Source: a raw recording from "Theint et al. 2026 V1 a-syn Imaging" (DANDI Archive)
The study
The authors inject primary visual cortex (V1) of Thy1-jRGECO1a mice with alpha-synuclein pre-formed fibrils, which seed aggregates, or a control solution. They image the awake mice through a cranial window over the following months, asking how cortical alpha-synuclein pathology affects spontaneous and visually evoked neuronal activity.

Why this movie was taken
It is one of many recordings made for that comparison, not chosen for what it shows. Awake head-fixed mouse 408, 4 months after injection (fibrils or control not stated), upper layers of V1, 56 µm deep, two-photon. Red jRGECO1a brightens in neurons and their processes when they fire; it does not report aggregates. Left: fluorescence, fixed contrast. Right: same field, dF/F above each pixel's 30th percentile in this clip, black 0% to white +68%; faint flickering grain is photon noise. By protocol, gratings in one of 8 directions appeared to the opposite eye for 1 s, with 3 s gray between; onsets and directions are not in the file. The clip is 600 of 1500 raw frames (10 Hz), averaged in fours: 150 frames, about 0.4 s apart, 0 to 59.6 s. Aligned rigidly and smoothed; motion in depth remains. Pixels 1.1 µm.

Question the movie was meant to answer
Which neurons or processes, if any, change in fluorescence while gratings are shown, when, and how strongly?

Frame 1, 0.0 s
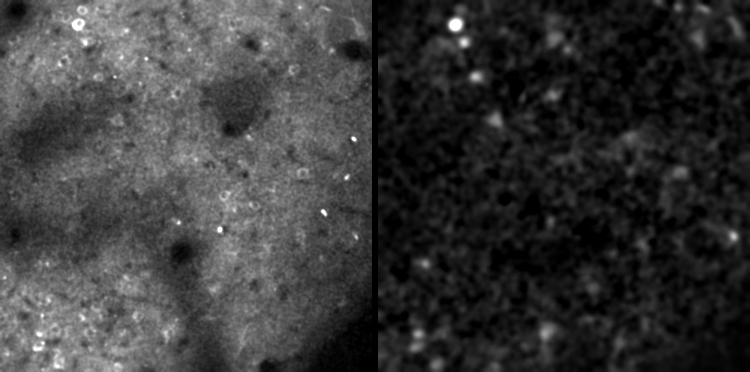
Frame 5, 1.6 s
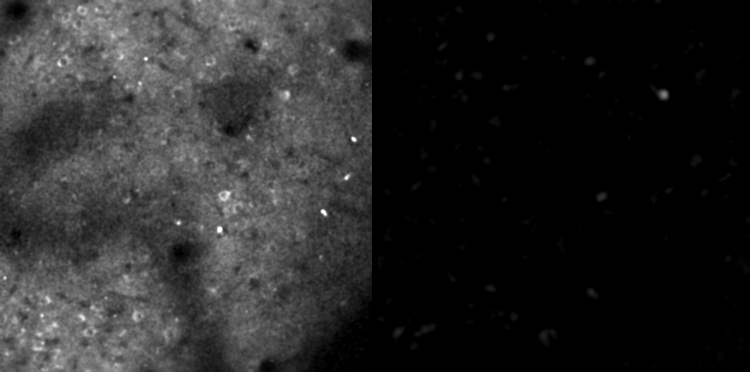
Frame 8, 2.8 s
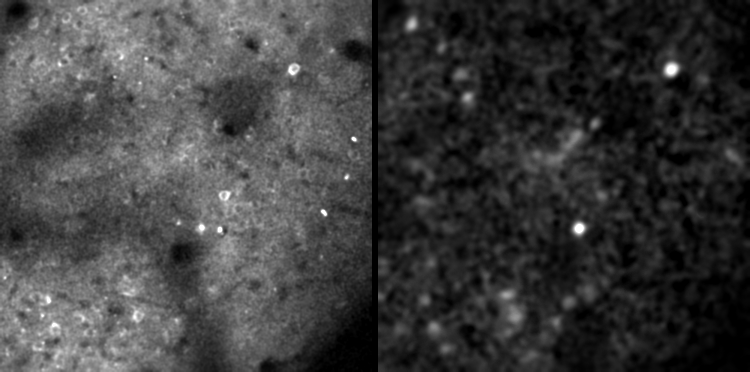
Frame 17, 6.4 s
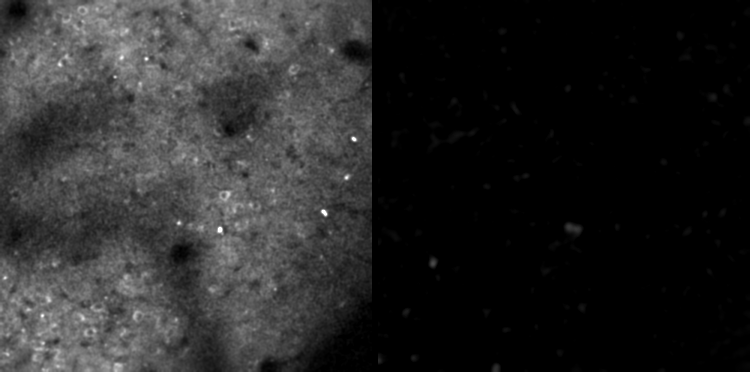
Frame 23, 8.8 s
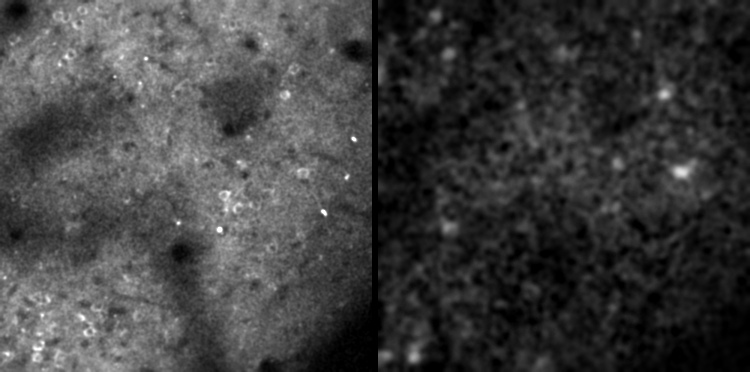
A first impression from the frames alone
A small group responds on almost every grating cycle although direction varies. The three sites rise near successive multiples of 4 s, and the upper-field body does so on all fifteen. V1 excitatory cells are usually direction or orientation tuned, so responding to nearly every trial is unusual. They may be broadly tuned cells, cells driven by luminance or contrast change, or cells reporting an arousal or movement reaction to each stimulus. The periodicity is measured, its cause inferred. Layer 1 is known to receive thalamic and feedback axons, so the process need not belong to a local cell.

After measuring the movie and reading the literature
A few visual-cortex sites answer nearly every grating
In one minute of recording from one mouse's visual cortex, three sites brightened on most or all of fifteen 4-second cycles, as expected of the known minority of visually driven cells with little direction preference, although the directions shown were not recorded.

Directions, onsets, pupil and running were not recorded in this file, so 'regardless of direction' cannot be tested directly. What can be tested is whether three named sites in mouse visual cortex, a soma, a body and a curved process, brighten with nearly every grating.

They do. Each repeats at 4.00 s to within 0.01 s, beyond every one of 2000 shuffles. The body responds in 15 of 15 cycles, the process in 13-14 and the soma in 11-13. Such behaviour is rare: 4 of 92 sites pass the criterion, two of them marginally, and none does at any of four other periods. The same mouse's spontaneous movie has 0 of 52. Three of four other grating movies have such sites, but convincingly only mouse 969 (6 of 142, two at 15 of 15); mouse 649 has none of 20.

The checks turned up an artefact. Vessel shadows and dark tissue brighten by similar absolute amounts in all 15 cycles for about two frames. This looks like screen light reaching the detector, a known hazard, though that is inferred. It does not make the three signals: in unnormalised fluorescence they rise 121-253 units, far more than the pulse, and peak a frame later. Frame averaging and scaling cannot create them either, since the spontaneous movie was processed identically. Averaging does limit timing to 0.4 s. If the pulse marks grating onset, the body rises in the same bin and the others mainly in the next, which favours visual drive over a behavioural reaction but cannot exclude anticipation. The pulse also hints that screen brightness rises, so a luminance response stays open.

Equal response on every trial holds for the body alone. Its trial spread (3.3) is no more than noise (3.5), which bounds its orientation selectivity near 0.29 if directions were evenly sampled. The process could be moderately tuned; the soma varies 17-fold and weakens in later cycles. The body is diffuse, so it may blend cells. A residual correlation of 0.24 between body and process is unexplained. The process is thick and branched, more like a pyramidal dendrite than an axon, but it was not traced.

The nearest paper opened, PMC5955581, leaves about 14% of responsive awake V1 excitatory cells without significant tuning; another finds about 24%, though fewer among superficial strong responders. Tuft dendrites respond to gratings too. The source paper could not be opened. The best account, about 80% likely, is ordinary visually evoked activity; what remains new is one unusually reliable spot. Treatment is unknown, so nothing bears on alpha-synuclein.

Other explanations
Luminance or contrast step rather than orientation-blind grating drive (about 35% as a contributor, not exclusive): for, the pulse suggests detected screen light rises with each grating; nothing here excludes it.
Arousal or movement reaction (about 10%): for, sites are far apart and body-process residual correlation is 0.24; against, soma residual correlations are 0.01-0.07, image shift and focus are not 4-s locked, and onset is fast. Pupil and running not available.
Anticipation of a fixed rhythm (about 5%): for, the body rises in the same bin as the pulse, so no latency is resolved; against, no rise in the bin before (-0.3). Fixed intervals cannot exclude it.
Stray light, z-motion or display artefact (about 3%): stray light probably exists but is field-wide, smaller and peaks earlier.
Mixture of tuned cells in one out-of-focus spot (about 20-25% for the body): for, diffuse and without a ring; against, trial sizes vary no more than noise.
Thalamic or feedback axon for the process (about 10%): against, thick branched shape in a Thy1 line with L2/3 and L5 pyramidal labelling; no tracing was possible.
Effect of alpha-synuclein: untestable, treatment unknown.

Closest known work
Nearest: PMC5955581 (opened, passages): awake mouse V1 L2/3 excitatory cells, gratings; 3023/4535 responsive, of which 2073 orientation- and 540 direction-tuned, leaving about 14% (my subtraction; the paper's figure shows some untuned cells with no increase over gray). Same: non-tuned cells are a regular minority. Differs: it stresses high trial variability, while this body is reliable. Left as new: only one reliable spot, without direction labels.
PMC7092962 (opened, passages): about 24% of responsive cells fail the orientation screen; against this reading, superficial and strong responders are more selective. Differs: OGB-1, 150-350 um.
PMC6974354 (opened, passages): L5 apical tufts in awake V1 during gratings, some neurons untuned (OSI<0.3). Differs: identified cells, GCaMP6s.
PMC8918919 (opened, passages): LP and LGN boutons in V1 layer 1 at 50-70 um, orientation-selective. Differs: axons.
PMC6181368 (opened, passages): Thy1-jRGECO1a V1 cells, tuned responses, OSI similar to other sensors. Differs: anaesthetised, 100-250 um.
PMC6448874 (opened, passages): monitor shuttered to avoid stimulus light leak in two-photon imaging; relevant to the pulse.
PMC3327881 (broadly tuned inhibitory neurons): not openable, title only from another paper's references.

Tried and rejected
Bodies (293,69) and (286,94) as the 'upper-field body': not locked enough; the second peaks about 1 s later, perhaps a grating-end response.
Averaging, excerpting, projection: 4-frame averaging gives exactly 10 frames per 4 s, but this cannot create a rhythm confined to a few sites, absent in the identically processed spontaneous movie and at 0 sites for other periods. It does blur latency to 0.4 s, and a single plane cannot separate overlapping cells. The 60 s excerpt of a 150 s recording limits trials to 15. The dF/F scaling and local normalisation are not the cause: raw fluorescence shows it.
Motion or focus: not locked.
One common neuron or signal: residual correlations 0.07 and 0.01 with the soma; 0.24 body-process is left unexplained.
Eight-trial repetition as a direction cue: n versus n+8 correlations 0.55, -0.70, -0.48 with 7 pairs; uninformative.
Own correction: the fourth passing site is a separate edge site at (271,365), not part of the three.

